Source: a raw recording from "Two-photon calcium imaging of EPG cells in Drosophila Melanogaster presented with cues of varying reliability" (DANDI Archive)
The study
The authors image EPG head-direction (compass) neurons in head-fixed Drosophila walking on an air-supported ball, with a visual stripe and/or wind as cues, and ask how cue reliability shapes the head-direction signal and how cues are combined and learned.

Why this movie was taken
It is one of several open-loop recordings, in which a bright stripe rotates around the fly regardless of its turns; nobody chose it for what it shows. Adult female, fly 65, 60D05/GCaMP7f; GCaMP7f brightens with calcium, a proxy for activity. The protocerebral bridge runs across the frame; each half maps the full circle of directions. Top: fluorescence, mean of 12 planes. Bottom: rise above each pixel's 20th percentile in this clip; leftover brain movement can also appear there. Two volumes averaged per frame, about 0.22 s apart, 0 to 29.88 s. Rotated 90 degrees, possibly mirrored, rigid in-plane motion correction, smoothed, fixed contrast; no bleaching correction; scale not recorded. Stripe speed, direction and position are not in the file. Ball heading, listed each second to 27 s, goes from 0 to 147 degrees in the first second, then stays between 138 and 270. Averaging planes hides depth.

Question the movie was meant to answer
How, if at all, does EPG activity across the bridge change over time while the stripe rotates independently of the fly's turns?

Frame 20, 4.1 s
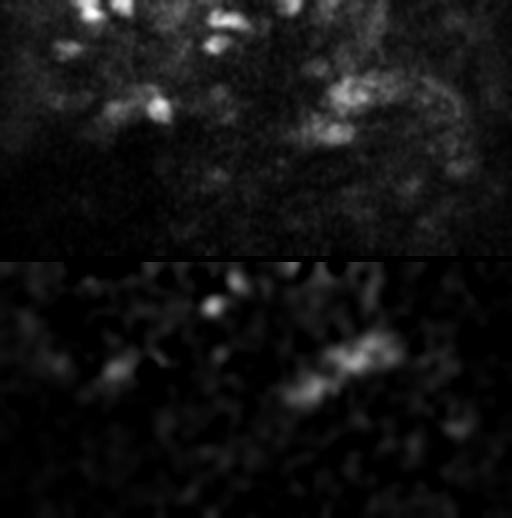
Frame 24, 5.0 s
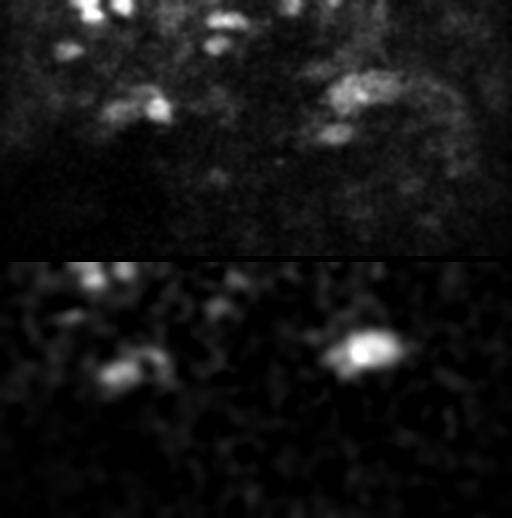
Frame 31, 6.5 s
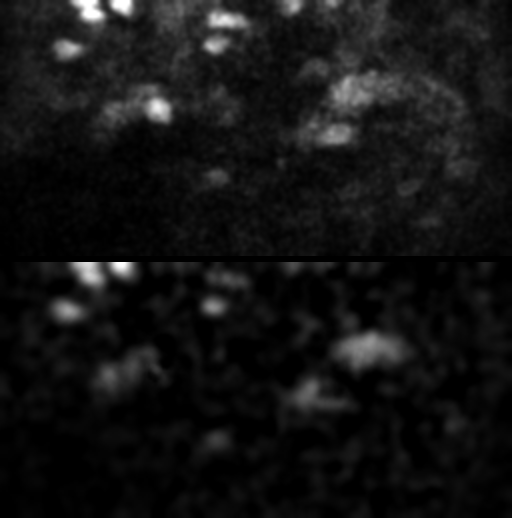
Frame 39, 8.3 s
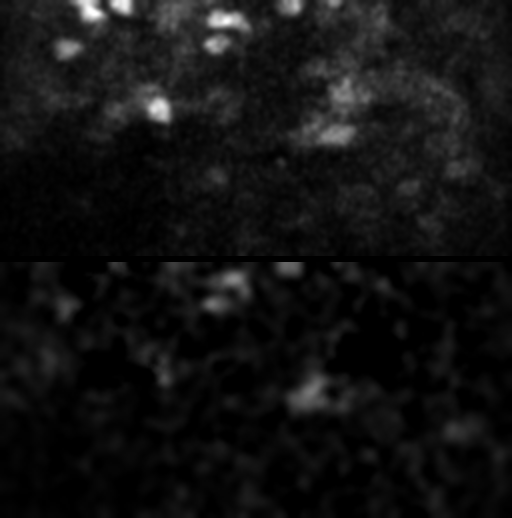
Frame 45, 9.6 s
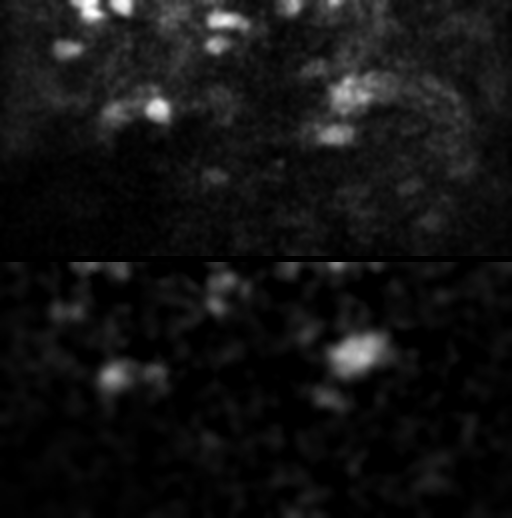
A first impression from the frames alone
At one ball heading the EPG bump sits at either of two positions, depending on turn direction, as if it leads the heading. Seen: ball heading reads 182 to 183 degrees at about 2, 10, 19 and 22 s. While heading is rising (2 and 19 s) the bump is at the medial end near the seam, the position otherwise paired with high heading. While heading is falling (10 and 22 s) it is on the inner arch, the low-heading position. The step farther from the seam is also already present at 17.0 s, with heading at 193 degrees, before the listed fall to 153 at 18 s. A bump that lags or sticks in place should do the opposite. Inference: EPG position may contain an angular-velocity term or anticipate the turn by a fraction of a second. A clock offset between behaviour and imaging would look the same, and so would offset drift. The summary's correlation was best without a time shift, but one-second readings cannot exclude a shorter lead.

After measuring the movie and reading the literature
Fly compass does not clearly lead its turns
A fruit fly's compass signal did sit at different places at the same ball heading, but only 3 of 8 clear turns in the clip shifted it the way a lead would, so a wandering link between compass and heading, of untested cause, is enough.

The tests that would settle a lead need heading at full rate, stripe position and a verified trigger; none is in the file. What follows is what one-second headings allow.

EPG neurons hold a bump of activity standing for the fly's heading. The first reader saw it medial at 2 and 19 s but on the inner arch at 10 and 22 s, all at heading 182-183 degrees, and suggested that it leads turns. The positions are right at 3 of 4 moments; at 19 s the bump is mid-switch. The turn labels are weaker: only 10 and 19 s are monotone turns, 2 s being a peak and 22 s a trough.

Counted over all clear turns, only 3 of 8 shift the bump as a lead would. At matched heading the rising-falling difference has the claimed sign but p=0.39, and the velocity term is 0.03 s with null SD 0.27 s. Linear interpolation gives 0.23 s, still within noise. Three of five switches are early, two late. The same fly's second clip leans towards a lead (6 of 9 turns, p=0.17) while its matched-heading split is opposite. In closed-loop fly 34 the bump lags by about 0.5 s. An injected lead of 1 s would have been seen; 0.3 s would not.

A wandering offset is enough: residuals persist for seconds, and a time trend explains more than velocity. Its cause is untested. C swings at about 5.7 s (p=0.021), a rhythm that sorts the reader's moments without any lead and is near the paper's 60 deg/s stripe speed. In 2 of 4 other open-loop movies (flies 63 and 66) the bump rotates significantly. Yet choosing the period on one half predicts the other poorly (p=0.155), the rhythm is not significant after removing heading, and the second clip does not repeat it. A dark corner shares the 5.7 s period, so stray light or motion may contribute. Opposite changes in separate cell-body spots (r=-0.69 and +0.55) argue that the alternation itself is neural. Plane averaging hides depth motion, and one-second excerpting of heading can itself create apparent rise-fall splits.

Nearest opened paper: PMC5440168, where E-PG bridge activity was alike for both turn directions and P-EN responses followed turns. The source passages read report no lead; Extended Data Fig. 7 could not be viewed. Verdict: real position differences, unsupported anticipation, nothing new established.

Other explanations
1. Angular-velocity term or anticipation: about 5%. For: 3 of 5 switches early; matched-heading difference has the claimed sign; second clip 6 of 9 turns, 0.16-0.24 s; linear interpolation 0.23 s. Against: 3 of 8 turns in the main clip, p=0.93 and p=0.39, opposite split in the second clip, lag in fly 34. Leads below about 0.3 s are not excluded.
2. Constant clock offset as sufficient cause: about 10%. For: headings end at 27 s, clip at 29.88 s; factor 1.04 with 0.5 s offset lifts r from 0.505 to 0.540. Against: switches are both early and late. A clock error could also produce fly 34's lag.
3. Offset drift without the stripe: about 45%. For: autocorrelated residuals, failed out-of-sample period. Against: raw rhythm p=0.021.
4. One-second sampling: almost certainly contributes; peaks and troughs get called rising or falling.
5. Motion, focus or stray light: unlikely as the main cause of the alternation, but not excluded as a contributor. Against: two cell-body spots move oppositely with C (r=-0.69 and +0.55) and residual in-plane shift is small (SD 0.04 and 0.21 display pixels). For: shift correlates with C at -0.25 and -0.28, dark corner at +0.27 after detrending and +0.52 before, and they share the 5.7 s period. Depth motion is hidden by plane averaging.

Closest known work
PMC5440168 (passages opened; Angular velocity integration in a fly heading circuit, eLife 2017) is nearest. Same: EPG bump in walking flies against angular velocity. P-EN neurons respond about 120-150 ms after turns; the P-EN bump leads E-PG in the ellipsoid body and lags it in the bridge; E-PG bridge activity did not differ between ipsilateral and contralateral turns. Different: no open-loop stripe conflict in the passages read, and offsets are between cell types rather than of E-PG over heading.
PMC12321575 (passages opened): same preparation and offset measure; no lead reported in passages read.
PMC10060160 (abstract only): rodent head-direction signals anchor to cues and drift without them.
PMC11703117 (abstract only): locust angular-velocity integration model.
Left as new: nothing established.

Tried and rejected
Clock offset and stretch: small gain. First positive control (AR1 noise, ratio of coefficients) unstable, SD 3-11 s, discarded; replaced by circularly shifted real residuals. Half-to-half prediction at a period chosen on the whole clip superseded by an out-of-sample period test, which failed. Dark-region brightness as a stripe readout: 5.7 s in the main clip, but not validated in fly 63. Velocity slopes in fly 63 (1.31 and 1.74 s) discarded because its bump does not track heading. Searches for an anticipatory fly compass found no matching title; a limited search.

